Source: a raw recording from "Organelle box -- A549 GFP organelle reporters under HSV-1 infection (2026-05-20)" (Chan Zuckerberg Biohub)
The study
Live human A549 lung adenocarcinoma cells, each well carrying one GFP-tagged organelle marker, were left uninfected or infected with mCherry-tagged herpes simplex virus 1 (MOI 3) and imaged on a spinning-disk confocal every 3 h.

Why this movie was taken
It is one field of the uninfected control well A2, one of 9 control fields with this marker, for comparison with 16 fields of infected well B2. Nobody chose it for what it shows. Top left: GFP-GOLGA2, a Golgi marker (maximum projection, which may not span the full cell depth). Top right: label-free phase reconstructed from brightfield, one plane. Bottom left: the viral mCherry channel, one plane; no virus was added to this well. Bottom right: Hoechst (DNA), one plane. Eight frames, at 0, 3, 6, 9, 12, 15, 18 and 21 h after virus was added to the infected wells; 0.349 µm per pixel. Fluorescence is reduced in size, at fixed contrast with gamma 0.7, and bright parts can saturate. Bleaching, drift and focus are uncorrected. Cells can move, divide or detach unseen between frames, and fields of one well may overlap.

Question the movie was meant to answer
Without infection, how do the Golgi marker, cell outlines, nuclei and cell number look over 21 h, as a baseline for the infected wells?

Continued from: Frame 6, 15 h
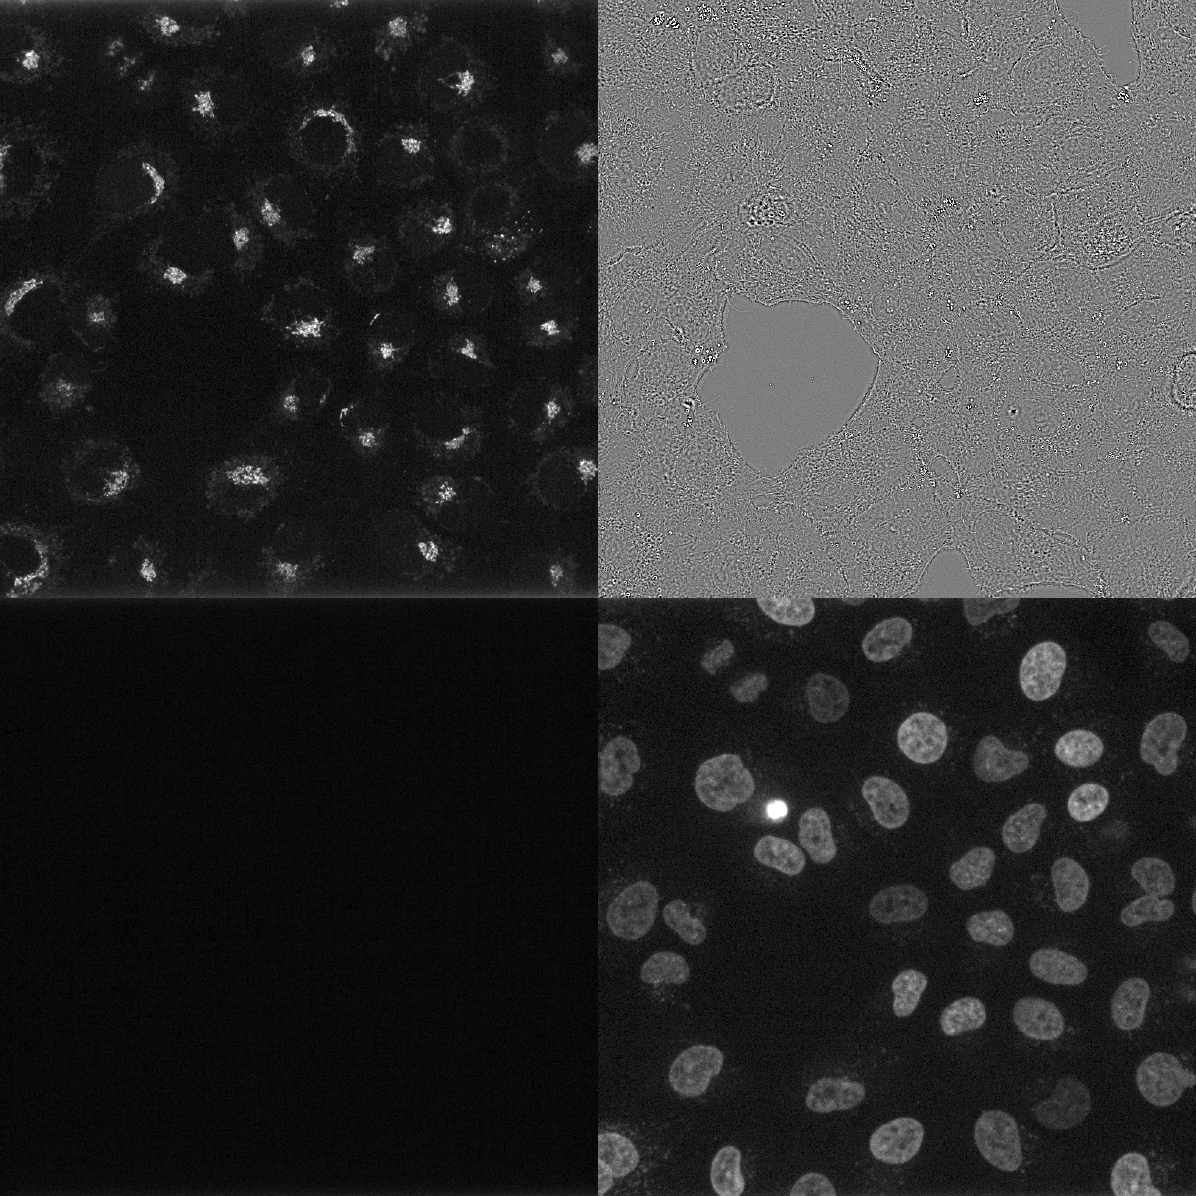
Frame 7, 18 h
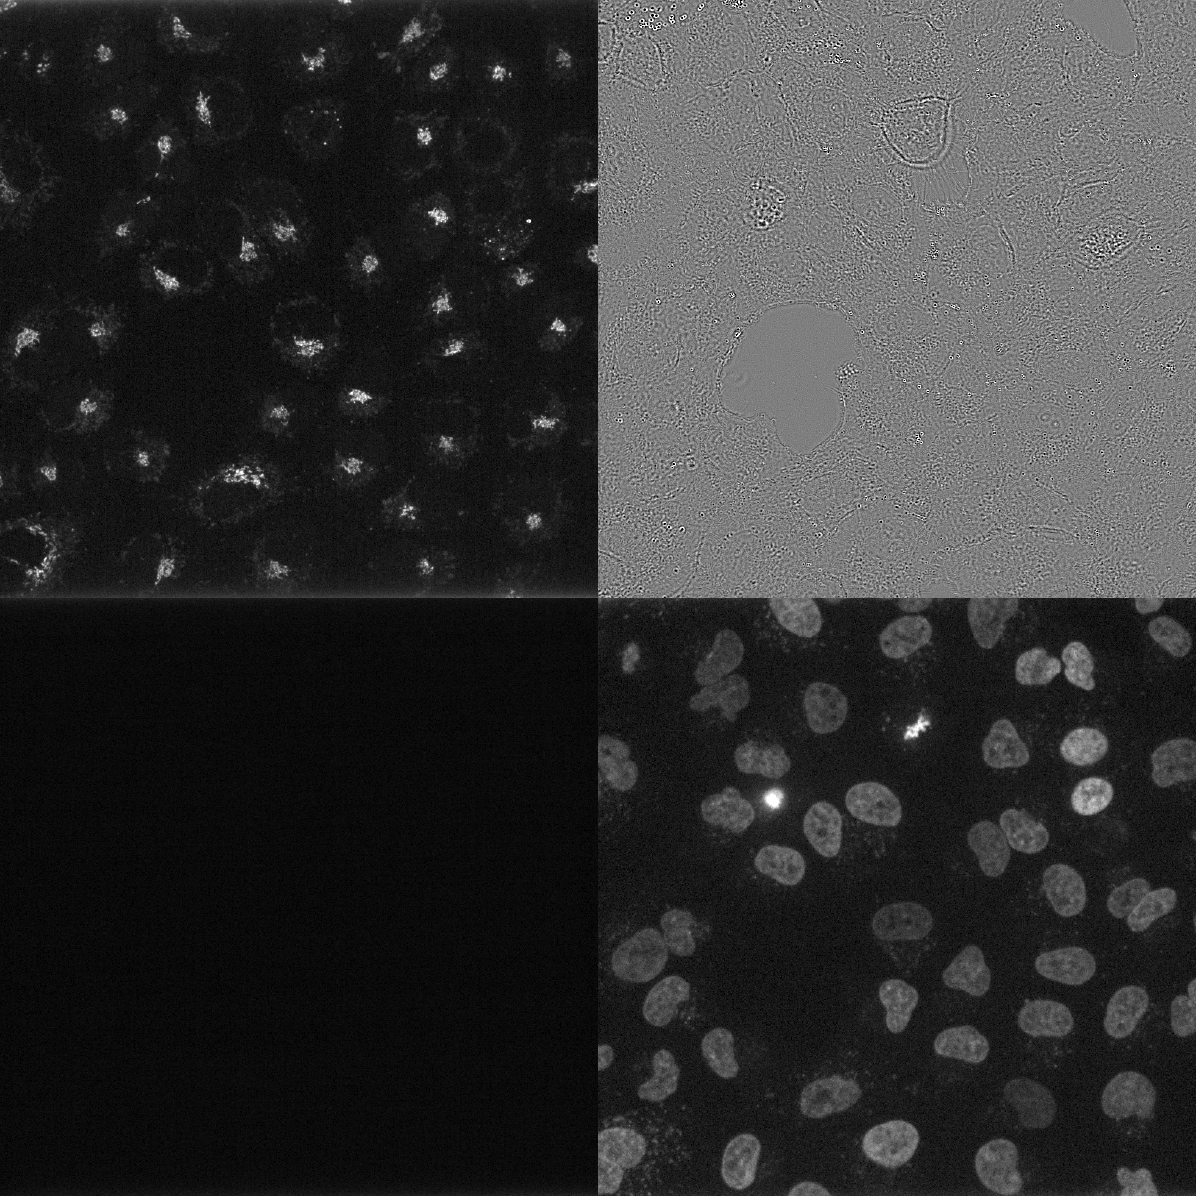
The uninfected cells go on dividing, and their stretched Golgi ribbons turn out to be only loosely linked to coming division. Of the arc-bearing cells, the one near the top has rounded on retraction fibres, with its chromosomes in an intense, ragged metaphase-like plate and its GOLGA2 reduced to faint haze and puncta. The one beside the pyknotic ball has become two lobed nuclei with separate clusters and stray pieces trailing between them. This fits ribbon unlinking in G2, but the first cell kept its arc for at least 9 h, and a large nucleus at the left has regathered its arc without dividing.

At least two other large nuclei, near the upper right and lower left, have become pairs with compact Golgi after having compact Golgi at 15 h. A touching pair has also replaced the rounded cell at the right edge, consistent with division. In the top left corner another cell is rounded and in late mitosis, probably anaphase or telophase: a small chromatin bar is in view, its sister apparently beyond the edge, and its formerly compact GOLGA2 is a few puncta. The neighbouring top-left daughters have enlarged and regained compact clusters, confirming recent mitotic exit, although one nucleus remains strongly lobed.

The pyknotic ball persists, and the cell with scattered puncta has still not recovered a ribbon. The bare gap is smaller as the cells spread and divide, and the viral channel stays dark.

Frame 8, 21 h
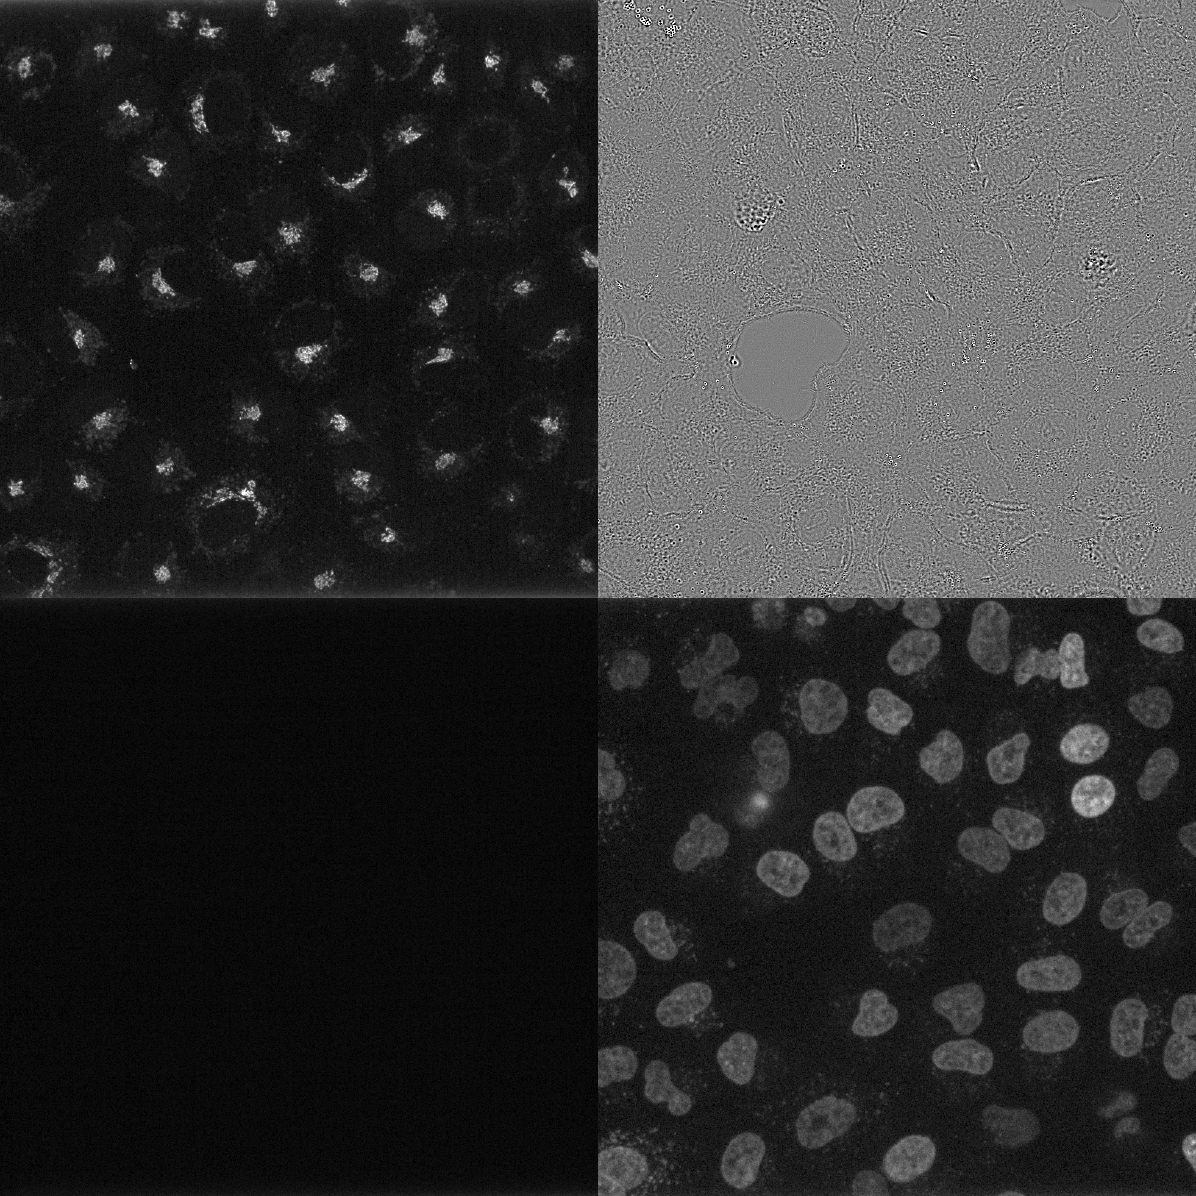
The uninfected cells again complete mitosis and rebuild their Golgi within 3 h. The metaphase cell near the top has become two flattened daughters: one has a compact GOLGA2 cluster, the other an arc against its nucleus, so arcs can follow division as well as precede it. The late-mitotic cell in the top left corner has flattened into a daughter with a rounded nucleus and a gathered Golgi. The lobed pair beside the pyknotic ball has moved apart, with compact clusters and no trailing pieces. Large nuclei at the right and top edges also appear to have become pairs with separate clusters. At the lower right, a large nucleus is replaced by two small, dim chromatin masses with weak GOLGA2, probably new daughters, though nuclear fragmentation is possible.

The pyknotic ball is blurred again, so focus probably explains much of its earlier change. The cell with scattered puncta has lost most of them, its nucleus is no longer visible and its granular body has shrunk, favouring death or detachment.

More than 50 nuclei, including edge-cut ones, now occupy the field, up from about 30; bare substrate has shrunk to about 2% of the field and the viral channel stays dark. The baseline is therefore proliferation with mostly compact Golgi and reversible mitotic dispersal.

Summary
In these uninfected A549 cells, the Golgi follows the cell cycle. In interphase, most cells gather GOLGA2 into one cluster beside the nucleus, typically facing about a fifth of its outline. In mitosis it falls to haze and puncta, and the daughters then rebuild it. At 0 h about 30 nuclei lay in islands with bare gaps. Metaphase-like cells with dispersed GOLGA2 appeared at 3, 6 and 18 h, with a further late-mitotic cell at 18 h, and their identifiable daughters had recovered recognisable Golgi by the next frame. A condensed nucleus with Golgi blobs at 9 h was two interphase nuclei by 12 h. Some daughters took longer: one pair with arcs at 12 h was compact at 15 h, and one strung-out Golgi of 6 h gathered over about 9 to 12 h. Kinase-driven disassembly and microtubule-based gathering are known from other work and were not measured here. By 21 h more than 50 nuclei were present and bare substrate had fallen from about 31% to 2% of the field. Two granular bodies probably mark dead or dying cells: one holds a Hoechst-bright ball sharpest at 15 to 18 h; the other came from a cell that showed only GOLGA2 puncta from 6 h while its nucleus faded.

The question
Without infection, most cells keep a compact Golgi, with arcs, loose strands and mitotic dispersal as normal variation. Outlines change from islands with open edges (0 h) to a nearly continuous sheet (21 h). Nuclei are mostly smooth ovals, but some are indented or lobed throughout. Typical nuclear Hoechst falls to about 40% of its starting value. Neither uniform bleaching nor dilution by division explains this alone, because two undivided sisters stop dimming after 6 to 9 h while another undivided cell keeps dimming. Numbers rise from about 30 to over 50, although migration may contribute. The viral channel stays dark throughout.

The movie answers this clearly for one field: 0 and 21 h show growth, and 6, 12 and 15 h show Golgi breakdown and recovery. Two other fields of the same well also nearly close their gaps (29% and 41% bare to 1% or less) with clearly more nuclei, so the growth is not peculiar to this field, though fields may overlap. In one infected field, by contrast, viral signal is present by 6 h, GOLGA2 lies in scattered bright pieces by 9 h, gaps stay open and nuclear number hardly rises. The answer remains partial because all controls come from one well and 3 h sampling misses the speed of reassembly.

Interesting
1. Large nuclei sometimes carry long GOLGA2 arcs or rings before dividing, which could reflect the ribbon unlinking known to occur in G2 (PMC9263219). Confidence is low: of 15 dividing cells that could be followed, only four had Golgi around a third or more of the nucleus in the preceding frame; one arc lasted from 6 to 15 h before mitosis at 18 h; another regathered without dividing; and arcs also follow mitosis. A lower-left corner cell stays extended from 3 to 21 h, but appears to hold two touching nuclei, so it may be binucleate rather than in G2. Imaging every 5 min with a FUCCI or PCNA reporter, plus photobleaching to test ribbon continuity, would decide.

2. The sister cells touching at 0 h both stay faint for GOLGA2 and undivided to 21 h, and keep the two brightest intact interphase nuclei among fully visible ones at the end. Another control field also has two GOLGA2-dim cells with its brightest Hoechst, though a third field shows the pairing less clearly. Shared low marker expression is likely; slower dye loss, for example through less ABCG2 efflux (a known Hoechst exporter, PMC5381900), is a guess, and so is cell-cycle delay, because 21 h may be less than one cycle. Anti-GM130 and a second Golgi antibody would separate low tag expression from a true Golgi difference; an ABCG2 inhibitor would test dye loss, and longer tracking with EdU would test arrest.

3. Hoechst puncta surround several nuclei from 0 h and most clearly at 21 h. They are several-fold denser on the Golgi side of the nucleus than opposite it, in nearly every cell measured. This favours dye in lysosomes or endosomes gathered near the microtubule centre, although that side also holds more cytoplasm; mitochondrial DNA or mycoplasma are not excluded. LysoTracker, a mitochondrial-nucleoid marker and mycoplasma PCR would distinguish these.

